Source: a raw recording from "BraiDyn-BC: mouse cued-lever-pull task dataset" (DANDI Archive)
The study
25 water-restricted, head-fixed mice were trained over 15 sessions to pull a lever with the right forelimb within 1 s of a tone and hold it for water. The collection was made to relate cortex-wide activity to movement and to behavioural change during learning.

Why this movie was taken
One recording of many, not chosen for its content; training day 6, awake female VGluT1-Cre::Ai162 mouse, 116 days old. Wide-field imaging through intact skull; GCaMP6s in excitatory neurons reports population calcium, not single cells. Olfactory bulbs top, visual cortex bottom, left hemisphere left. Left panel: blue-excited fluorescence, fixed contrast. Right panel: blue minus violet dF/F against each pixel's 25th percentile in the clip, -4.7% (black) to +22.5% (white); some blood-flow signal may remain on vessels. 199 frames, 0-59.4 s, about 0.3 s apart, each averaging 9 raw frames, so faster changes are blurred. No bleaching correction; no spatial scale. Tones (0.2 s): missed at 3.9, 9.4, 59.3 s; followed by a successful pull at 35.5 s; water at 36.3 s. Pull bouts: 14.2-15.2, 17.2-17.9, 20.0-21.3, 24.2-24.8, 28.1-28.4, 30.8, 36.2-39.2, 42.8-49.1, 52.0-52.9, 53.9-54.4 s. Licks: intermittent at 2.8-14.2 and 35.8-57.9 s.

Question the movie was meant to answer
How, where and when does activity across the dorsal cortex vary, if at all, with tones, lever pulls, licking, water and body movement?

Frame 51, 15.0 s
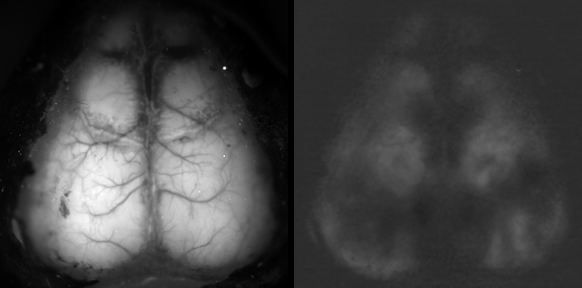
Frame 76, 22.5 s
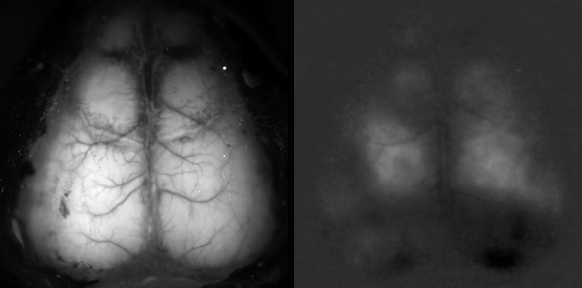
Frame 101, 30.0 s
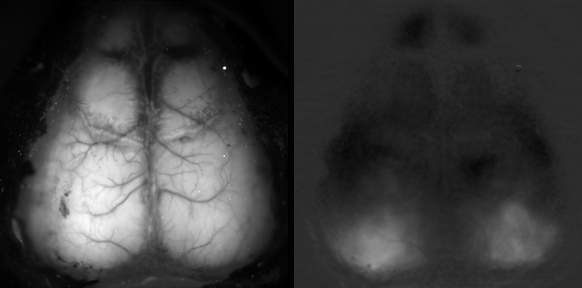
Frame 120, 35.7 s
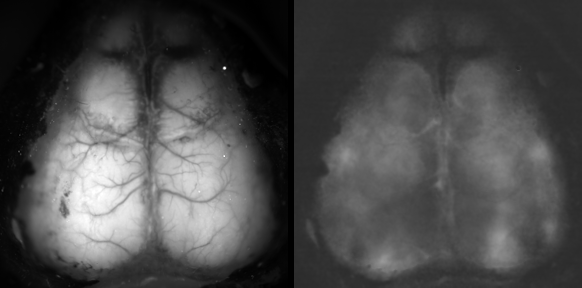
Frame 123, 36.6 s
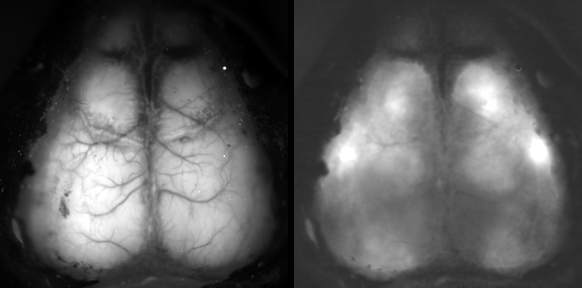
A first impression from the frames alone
A slow swing of about 3-4 s in parietal cortex and bulbs, with self-initiated pulls near its upswings. Seen: parietal cortex and/or the olfactory bulbs are low at 13.5, 16.8, 20.1, 23.7, 27.0, 30.0-30.3 and 33.9 s. They are higher at 15.0, 18.0, 21.9, 24.6-25.2, 28.8, 31-32 and 35.4-35.7 s. The six uncued pulls logged from 14.2 to 30.8 s fall near the rises, and the load sensor alternates between near-still and strong movement. Blood-flow vasomotion is usually slower, near 0.1 Hz. Inference: a slow arousal or motor-readiness cycle may gate when the mouse pulls, and may recruit the bulbs through sniffing. Otherwise the pulls simply come every few seconds and drive the swing. The sheets sample this stretch at about half the apparent period, so the regularity could be partly a sampling effect, although the notes from intermediate frames give similar trough and peak times. There are only about six cycles.

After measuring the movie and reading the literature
Mouse cortex surges with each self-started lever pull
In one 20-second stretch of one recording, a mouse made six unprompted lever pulls about 3 to 4 seconds apart and its limb cortex and olfactory bulbs brightened with all six, which is most simply ordinary movement-linked activity, although what causes what was not tested.

What cannot be decided comes first. No test here separates movement driving cortex from a brain state triggering movement, because pupil, nose and fast load and lever traces are not in the movies. A direct test of the movement reading, a load increase at rises without a pull, was weak: significant in 0 of 6 movies, with 2 s load bins.

What is seen is clear. From 13.5 to 35 s in one recording, a mouse made six unprompted pulls 2.7 to 4.2 s apart, and limb cortex on both sides rose by 9-15% with 6 of 6; the bulbs rose less, about 0.3 s later. Every pull lies in the early upswing (R 0.95, p 0.002). All frames were used, so sparse sheets did not create this.

The swing is not shown to be a rhythm. Its bump near 0.3 Hz beats autocorrelated noise (p 0.004) here but in 0 of 5 other clips. Irregular events, each followed by the measured transient, equal or beat the whole-clip peak in 31-66% of simulations and the window peak in 39%. The run was picked after the fact, and as regular a run occurs by chance in 10-25%.

Nor is it specific to pulls: 5 of 12 rises in this clip and 42 of 81 over six clips had no pull, half of the latter from one mouse that stopped pulling. Parietal level follows the load sensor in 6 of 6 movies, and in pull-free time in 5 of 5 testable ones. Parietal rises at uncued pulls reach p<0.05 in 4 of 5 other movies, 3 of 5 in blue alone; bulb rises in 1 of 5. Movement-linked activity is therefore my inference at about 80%.

Processing matters little for timing but some for size. Nine raw frames were averaged, so leads under 0.3 s are invisible. Black clipping hides most of the parietal depth at 13.5-13.8 s. Blue alone carries the swing, yet the inferred violet moves by about 2% and shares the bulb swing, so part of the bulb signal may be blood flow or motion.

The source paper describes pull-aligned cortex and pupil-like bulb activity. PMC9671502, opened, reports self-initiated pulls at narrow phases of 0.2-0.6 Hz limb-cortex oscillations, likely enforced by repeated pulls. Only the bulbs' part is left, on thin evidence. The finding is real, ordinary and known.

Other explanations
1. Intrinsic cycle that gates pulls, about 10%. For: tight phase, the AR(1) bump, a rise at 34.5 s without a pull, and weak load steps at pull-free rises. Against: no peak in 0 of 5 others, uneven dips at about 2, 9 and 13.5 s, irregular-event nulls. A small lead cannot be excluded: bins are 0.3 s, the log needs a lever threshold, and paws move before it.
2. Blood flow, about 5%. Against: blue alone carries the swing (r 0.97 parietal, 0.99 bulb). For: inferred violet is not flat, about 2-2.5% around pulls; in the parietal ROI it rises before the pull, in the bulbs it moves with the signal and lowers the corrected swing from sd 2.66 to 1.66. Subtraction enlarges the parietal swing slightly (4.08 to 4.55). Violet frames were not available.
3. Sparse-sheet sampling: excluded. Breathing alias at the raw rate: not testable.
4. Image motion: not settled. The shift estimator recovers an imposed shift but r with load is -0.20.
5. Tone delay after premature pulls (Fig. 3 caption): fits pulls running without tones, does not set their spacing.

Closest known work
Nearest, opened: PMC9671502. Same: widefield calcium, self-initiated lever pulls in narrow phases (crest or rising) in limb and other cortex, peaks mostly 0.2-0.6 Hz, strongest in limb, and oscillations described as likely enforced by repetitive recent pulls. Differs: uncued trained task, analysis of pre-pull data. Left as new: only the bulbs' accompanying swing, seen in one window and repeating at pulls in 1 of 5 movies; the passages read do not mention bulbs.
PMC12307678, opened in passages: pull-aligned activity in this dataset, bulbs follow pupil.
PMC13738511 and PMC13746218, only the abstract could be read: phase of a resting rotational mode at cue predicts a pull; cue-evoked; whether it uses this dataset is unknown.
PMC13326863, opened in passages: spontaneous whisking with whole-body twitches and pupil dilation; auditory cortex.
PMC10070758, not opened, search abstract: about 0.4 Hz LFP cycles locked to task events in awake rats.

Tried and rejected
Sparse-sheet alias: rejected. Blood flow as the main source in parietal cortex: not supported. Strict rhythm: not supported. Visual rise at pulls: p 0.36 in the main movie. Image shift as a movement proxy: failed its check. Load step at pull-free rises: came out weak, 0 of 6 significant. A check's CV 1.0 simulation had undefined values and is replaced by a check. A check scored 83 rises (44 without a pull) before edge exclusions; a check scored 81 (42). My first report said rises begin within 0.2 s with movement favoured by timing; timing alone does not separate the readings and that argument is withdrawn.

